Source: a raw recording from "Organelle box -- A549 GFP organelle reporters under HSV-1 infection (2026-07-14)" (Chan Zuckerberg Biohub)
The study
Live A549 human lung adenocarcinoma cells, each well carrying one GFP-tagged organelle marker, were left uninfected or infected with mCherry-tagged herpes simplex virus 1 (HSV-1) at MOI 3 and imaged on a spinning-disk confocal every 3 h.

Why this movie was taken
It is one of 18 uninfected control fields (wells A5, B5) for the PNPLA2 marker, to compare with 32 infected fields (wells C5, D5). Nobody chose it for what it shows. Four panels of one field: top left, GFP-PNPLA2 (a marker for lipid droplets), maximum projection that may not span the whole cell depth; top right, label-free phase, one plane; bottom left, the virus's mCherry channel, one plane, no virus added here; bottom right, Hoechst (DNA), one plane. Seven frames at 0, 3, 6, 9, 12, 15 and 18 h after virus was added to the infected wells; 0.351 µm per pixel. Contrast is fixed, with gamma 0.7 on fluorescence, and the brightest parts can saturate. Bleaching, drift and focus are uncorrected. Cells can move, divide or detach unseen between frames, and fields of one well may overlap.

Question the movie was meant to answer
Without virus, how do the PNPLA2 signal, the cells and their nuclei look over 18 h, and does any of it change?

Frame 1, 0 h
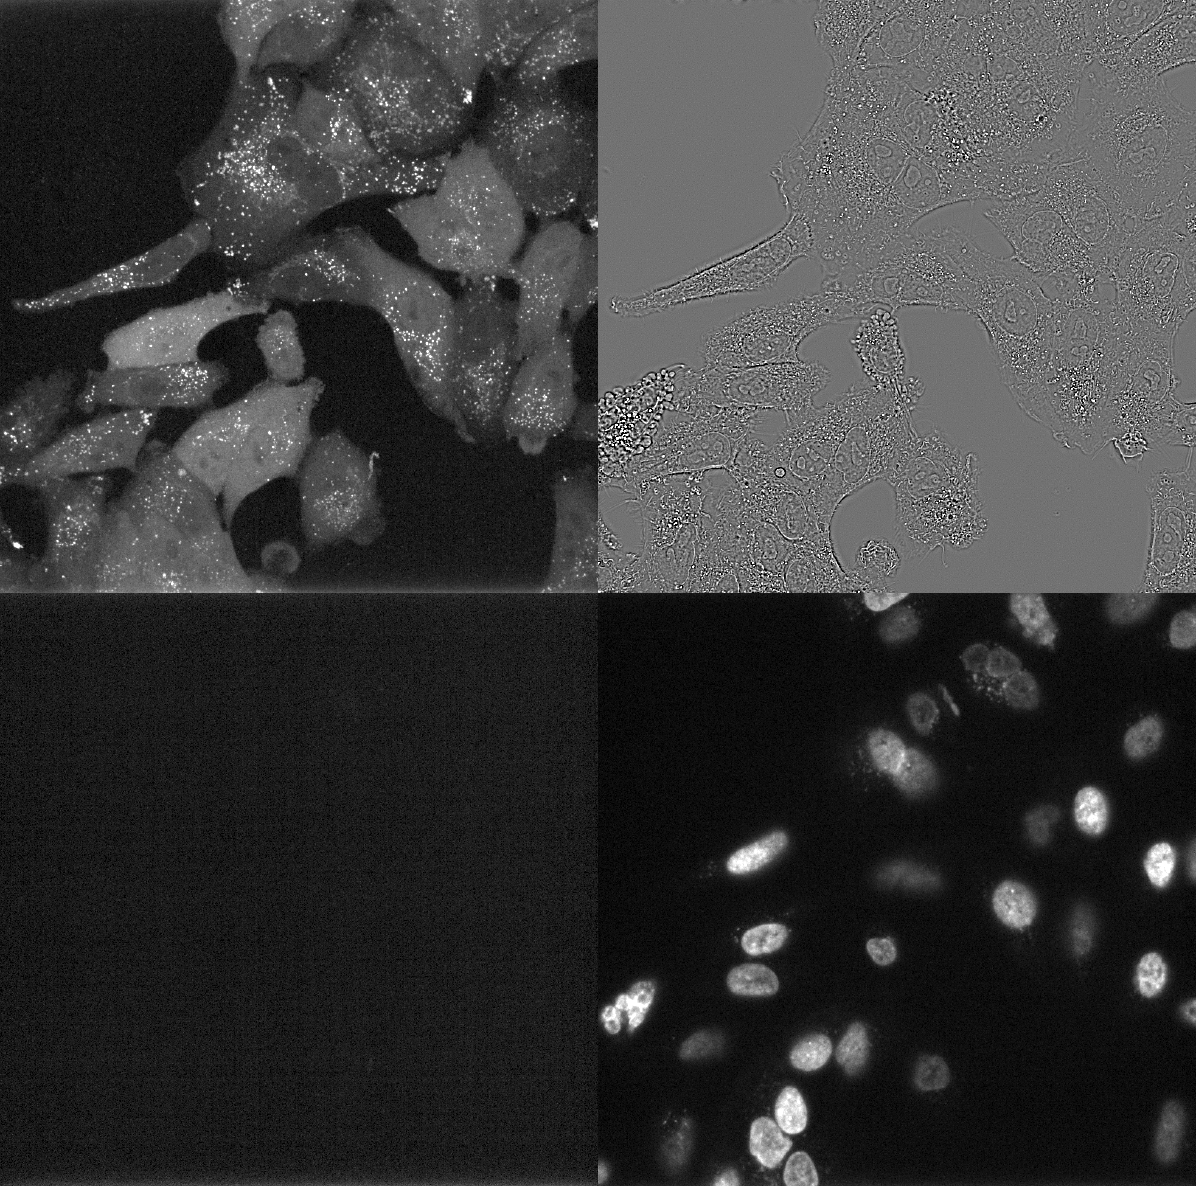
These A549 lung carcinoma cells store fatty acids as triglyceride in lipid droplets. PNPLA2 (ATGL) carries out the first cut that releases those fatty acids for oxidation, membrane synthesis and signalling. In other work the lipase moves between the cytosol and the droplet surface, where CGI-58 activates it and G0S2 restrains it, so its GFP tag reports where the lipase sits rather than how fast lipolysis runs. With no virus added, this field sets the baseline of droplet marking, growth, movement and death against which HSV-1 effects can be judged.

At the start, most cells are spread and attached, in a patchy sheet with open ground to move into. PNPLA2 occupies both pools: discrete puncta, probably on droplets, crowd the cytoplasm of some cells, while neighbours show mostly diffuse signal with few puncta. This variation probably combines uneven expression with differing lipid stores. Most nuclei are smooth, oval and in interphase, and their uneven Hoechst brightness partly reflects their height relative to the single plane. One cell at the left edge is packed with vesicles and has a bright, lobed nucleus, so it is probably stressed or dying without any virus. The mCherry channel shows only background, as expected.

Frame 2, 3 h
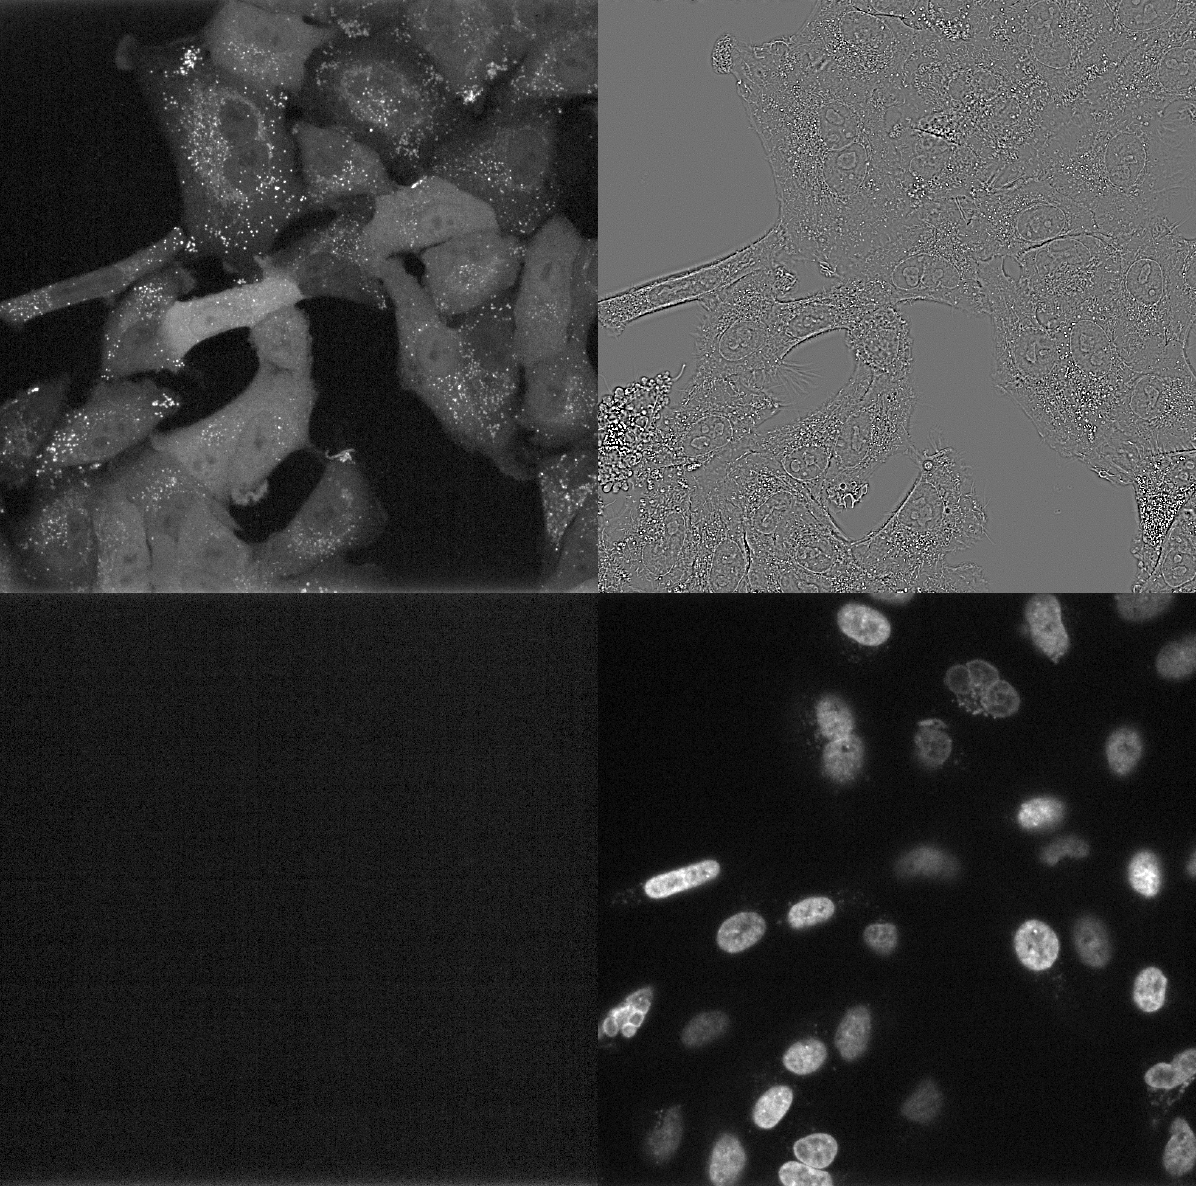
The uninfected cells are mainly migrating and remodelling their contacts, probably through actin-driven protrusion and integrin adhesion, while their bright PNPLA2 puncta become sparser. The spindle cell has slid outward with its nucleus stretched along its axis. The compact, vesicle-rich cell in the central gap has flattened and joined its neighbours, so it was probably still spreading at 0 h. Fine threads at the edge of the cells bridging that gap look like retraction fibres, left where a margin withdrew.

PNPLA2 still occupies both pools and the cell-to-cell contrast persists, but bright puncta have fallen by about a fifth across the field. The diffuse pool of the brightest cell is unchanged, so uniform bleaching is an unlikely cause. Droplet consumption, release of the lipase into the cytosol, or cell flattening remain possible. In the large cell at the upper left, puncta now surround its paired nuclei, consistent with droplet transport or cell reshaping.

The vesicle-packed cell remains attached with its lobed nucleus, which argues against rapid apoptosis and favours slow stress. A clustered, dim trio of nuclei also persists, possibly one multinucleate cell. No mitosis is evident, and mCherry stays at background.

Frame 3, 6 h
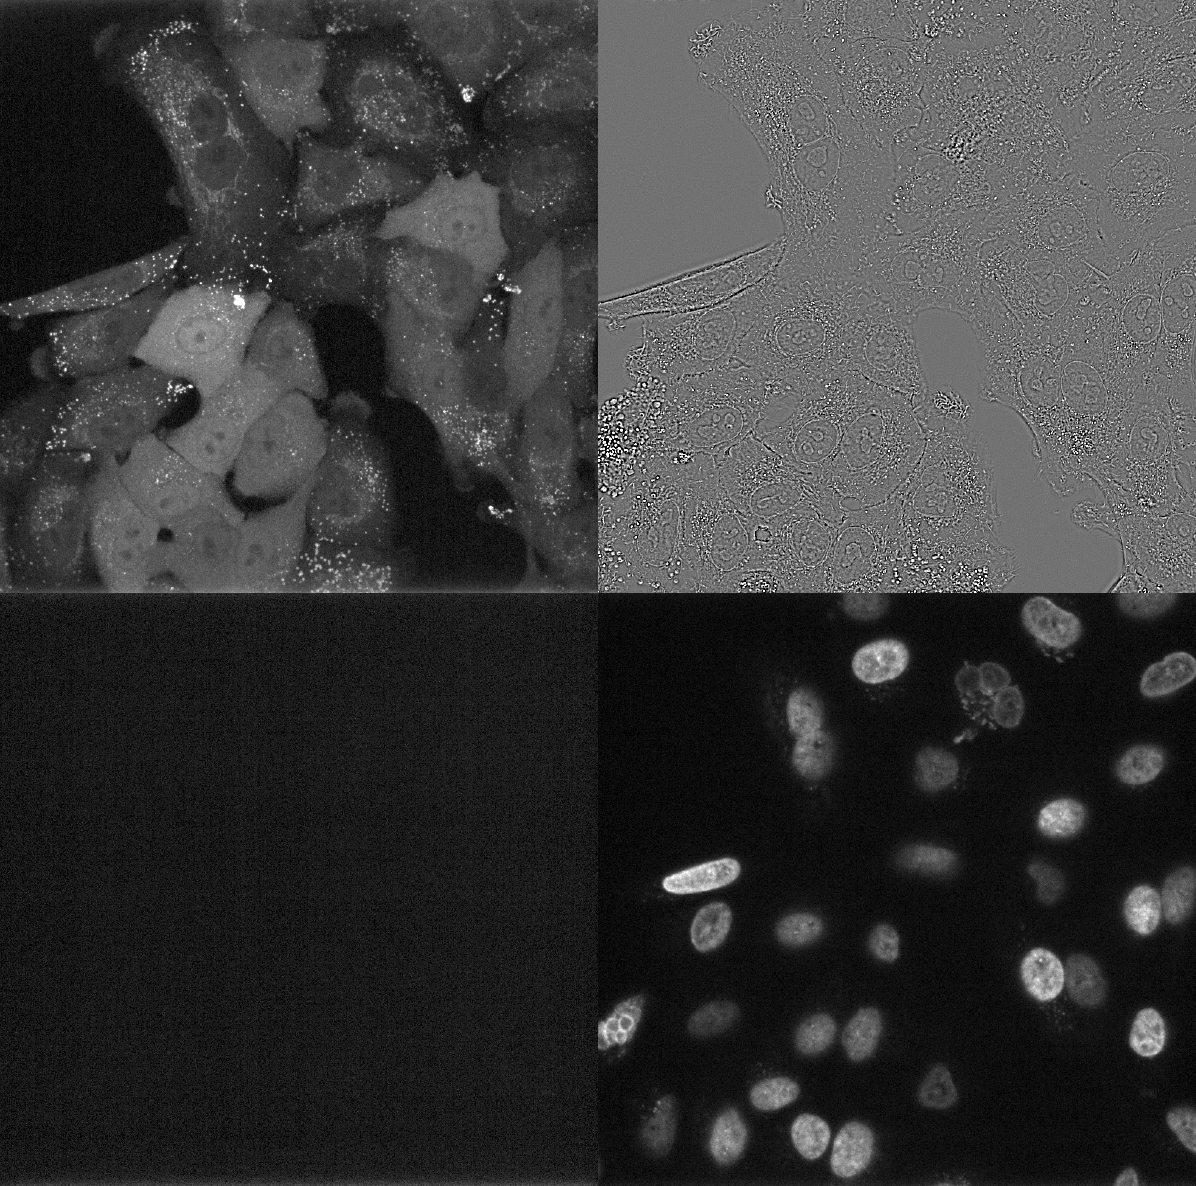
The uninfected cells are now closing gaps, probably as Rac- and Arp2/3-driven protrusion advances their margins until they meet and form contacts. Open ground has dropped from about a third of the field to a quarter. The lower group has packed into a near-continuous sheet, the arch-shaped gap beneath the bright bridging cell has shrunk from about 730 to 100 µm², and the fine threads beside it are gone; the larger central gap is still open. The bridging cell has widened into a flat polygon. Its nucleus is dimmer and less elongated, as expected if the cell flattened, though focus could contribute.

PNPLA2 stays diffuse with puncta, but bright puncta continue to thin out, even though a punctum-rich cell has entered at the bottom edge. In the binucleate cell at the upper left they are about a third fewer and gather toward the outer end, fewer ringing the nuclei. Transport along microtubules and cell reshaping could move them; droplet turnover or lipase release could remove them.

Hoechst specks near the three-nucleus cluster are more evident, possibly dye in lysosomes or mitochondrial DNA; the nuclei themselves look intact. The vesicle-packed cell persists. No mitosis is caught, and mCherry stays at background.

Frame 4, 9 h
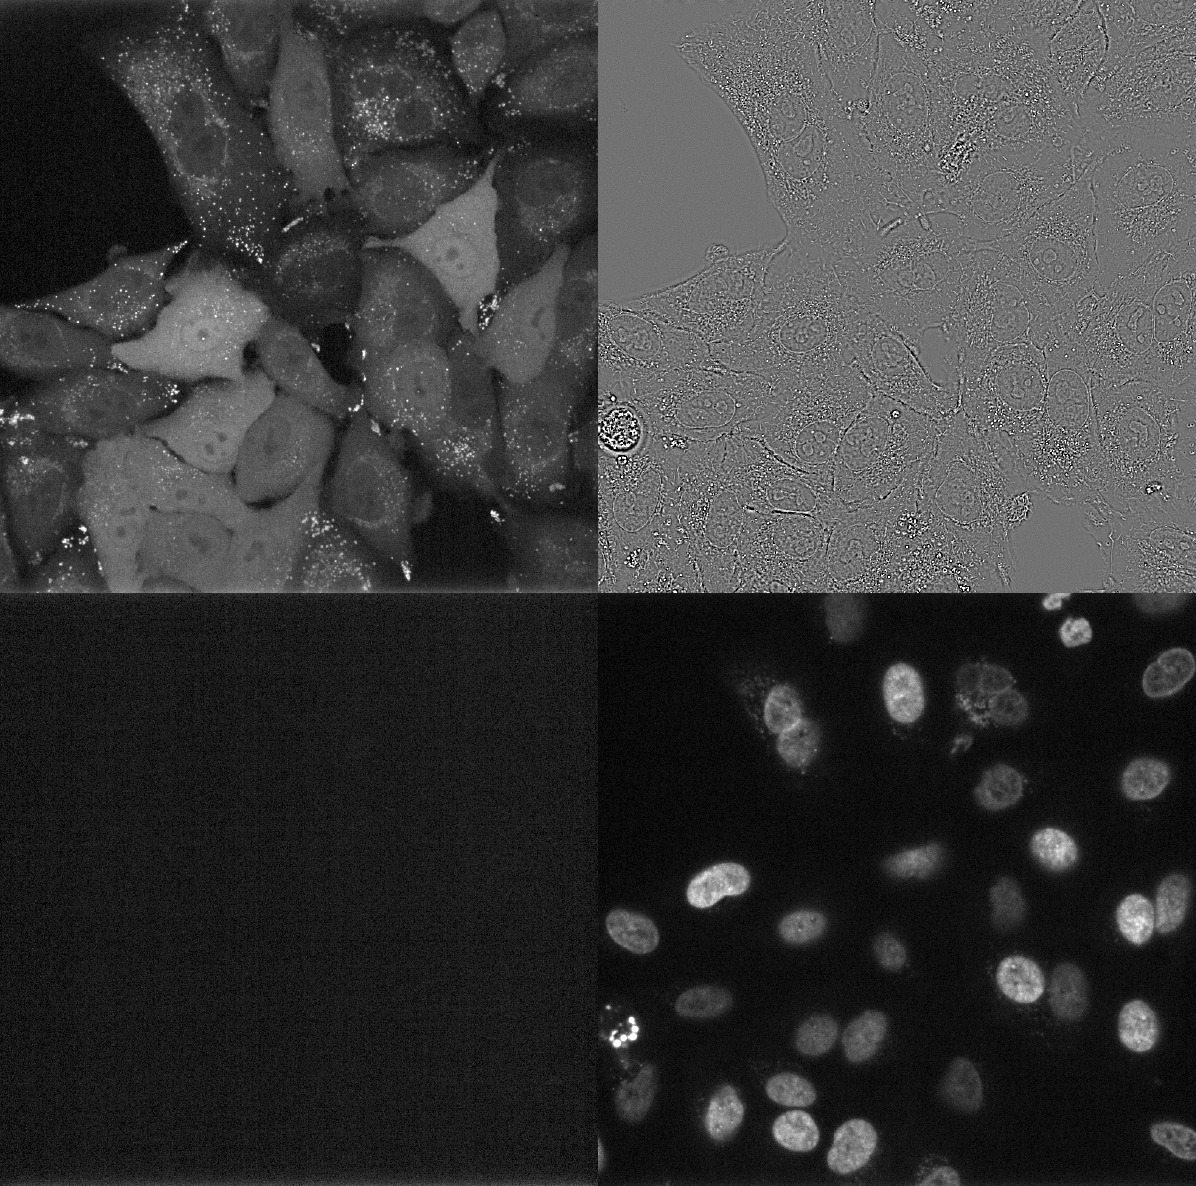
One resident of this uninfected field is now dying, almost certainly by apoptosis. The vesicle-packed cell at the left edge has rounded up, and its lobed nucleus has collapsed into very bright Hoechst beads, consistent with caspase-driven chromatin condensation and fragmentation. The slow stress noted earlier therefore probably ended in apoptosis within 3 h. Infected wells need this background death subtracted.

Another cell has probably divided between frames: at the top edge, a large, bright interphase nucleus has given way to two small, compact, lobed ones, as in daughters re-forming nuclei, though mitosis itself was not caught.

Survivors keep spreading. The spindle cell has broadened into a triangle and its nucleus has relaxed into a bean shape. Neighbours have met across the central gap and roughly halved it, leaving a small pocket and a larger opening toward the lower right.

The number of bright PNPLA2 puncta has held steady since 6 h. In the trinucleate cell they recover and cluster more tightly beside the nuclei, near the Hoechst specks, probably through perinuclear organelle transport. mCherry remains at background.

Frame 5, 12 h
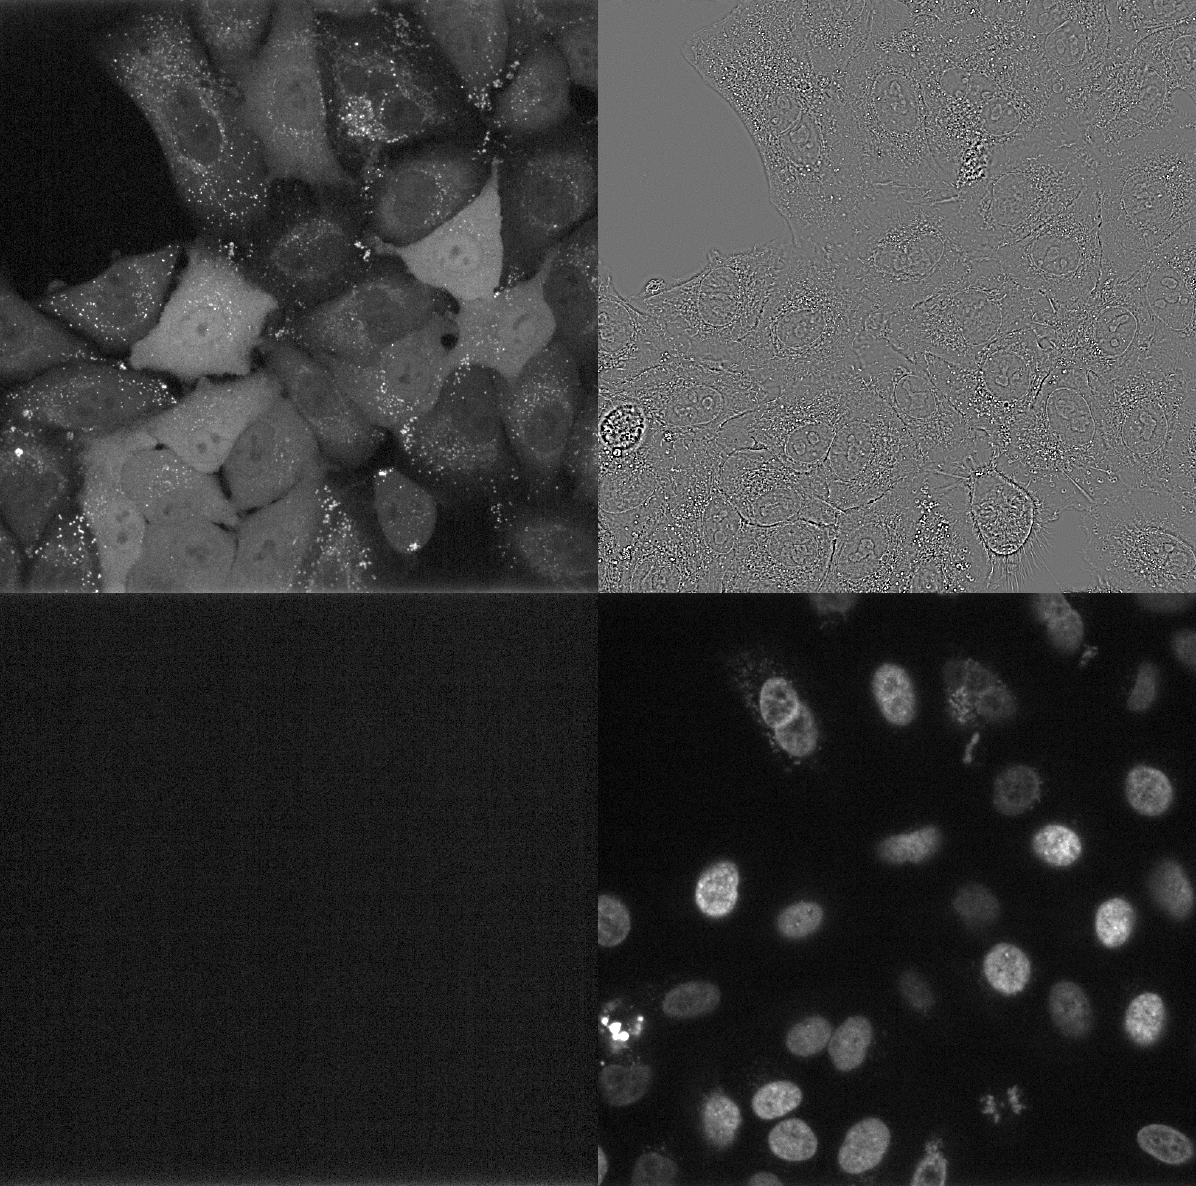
A cell in the lower right has almost certainly entered mitosis, giving the first direct view of division in this uninfected field. It was flat with an oval interphase nucleus at 9 h. Now it is rounded, held by radiating retraction fibres that probably keep adhesion sites for re-spreading. Its DNA forms two ragged, roughly parallel groups about 9 µm apart, with a small clump between them. That suggests anaphase, though in one plane a ring of prometaphase chromosomes seen end-on could look alike. Diffuse PNPLA2 shows no nuclear outline, consistent with nuclear-envelope breakdown, and bright puncta lie at opposite ends. The dim groups differ from the apoptotic cell's bright beads, which have merged into fewer, larger masses.

At the top edge, the compact nuclei have given way to larger, smoother, dimmer ones, supporting the proposed division, although identities are uncertain.

Elsewhere, spreading cells have closed the upper part of the central gap; the open ground that remains surrounds the rounded mitotic cell. PNPLA2 keeps its diffuse and punctate pools, with a tight cluster still beside the trinucleate cell's nuclei. Hoechst specks around the binucleate cell's nuclei are clearer. mCherry remains at background.

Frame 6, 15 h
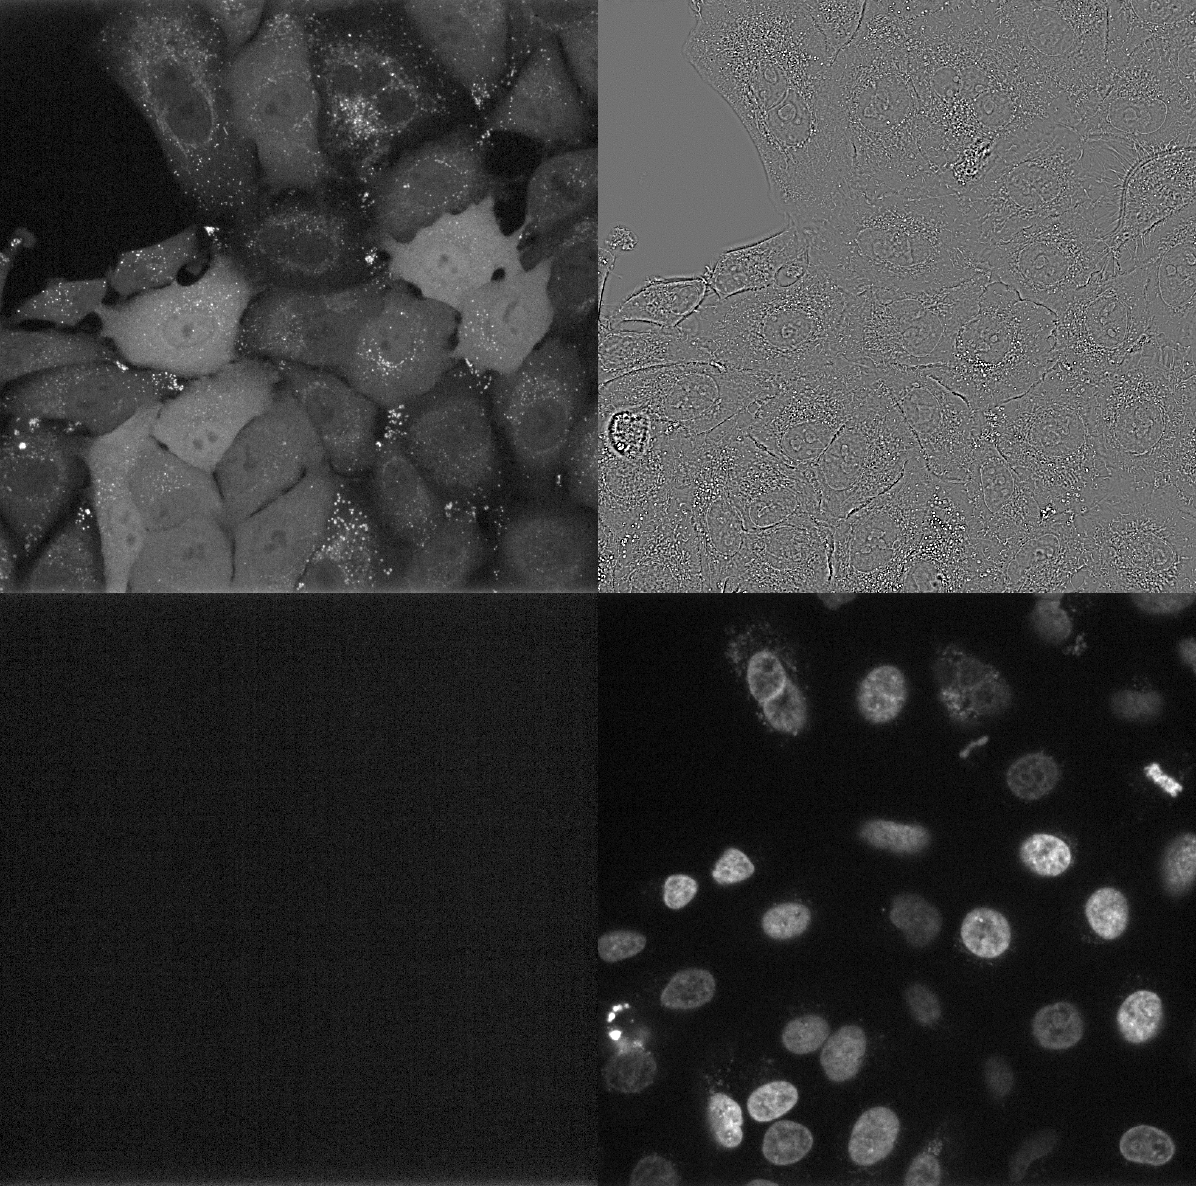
Several cells of this uninfected field are dividing. The mitotic cell in the lower right has apparently divided: two flattened cells with dim, smooth nuclei lie where it stood, so chromosomes probably separated and envelopes re-formed within 3 h. Along the open edge at the left, the former spindle cell has probably divided unseen, its large, bright nucleus replaced by two small, compact ones in separate small cells.

Near the upper right edge, a third cell is in metaphase: its interphase nucleus has become a dense, ragged Hoechst bar about 15 µm long, chromosomes aligned on the spindle and seen edge-on. Its rounded margin and retraction fibres border a newly opened gap, probably made by mitotic rounding.

Bright PNPLA2 puncta drop again, by about a fifth across the field and more steeply in the binucleate cell, while the trinucleate cell keeps its perinuclear cluster. Droplet turnover or lipase release could explain this, as could focus; some bleaching is possible too, because diffuse PNPLA2 in the brightest cell is now slightly lower. The apoptotic cell is smaller but still attached, its condensed chromatin redistributed into peripheral pieces. mCherry stays at background.

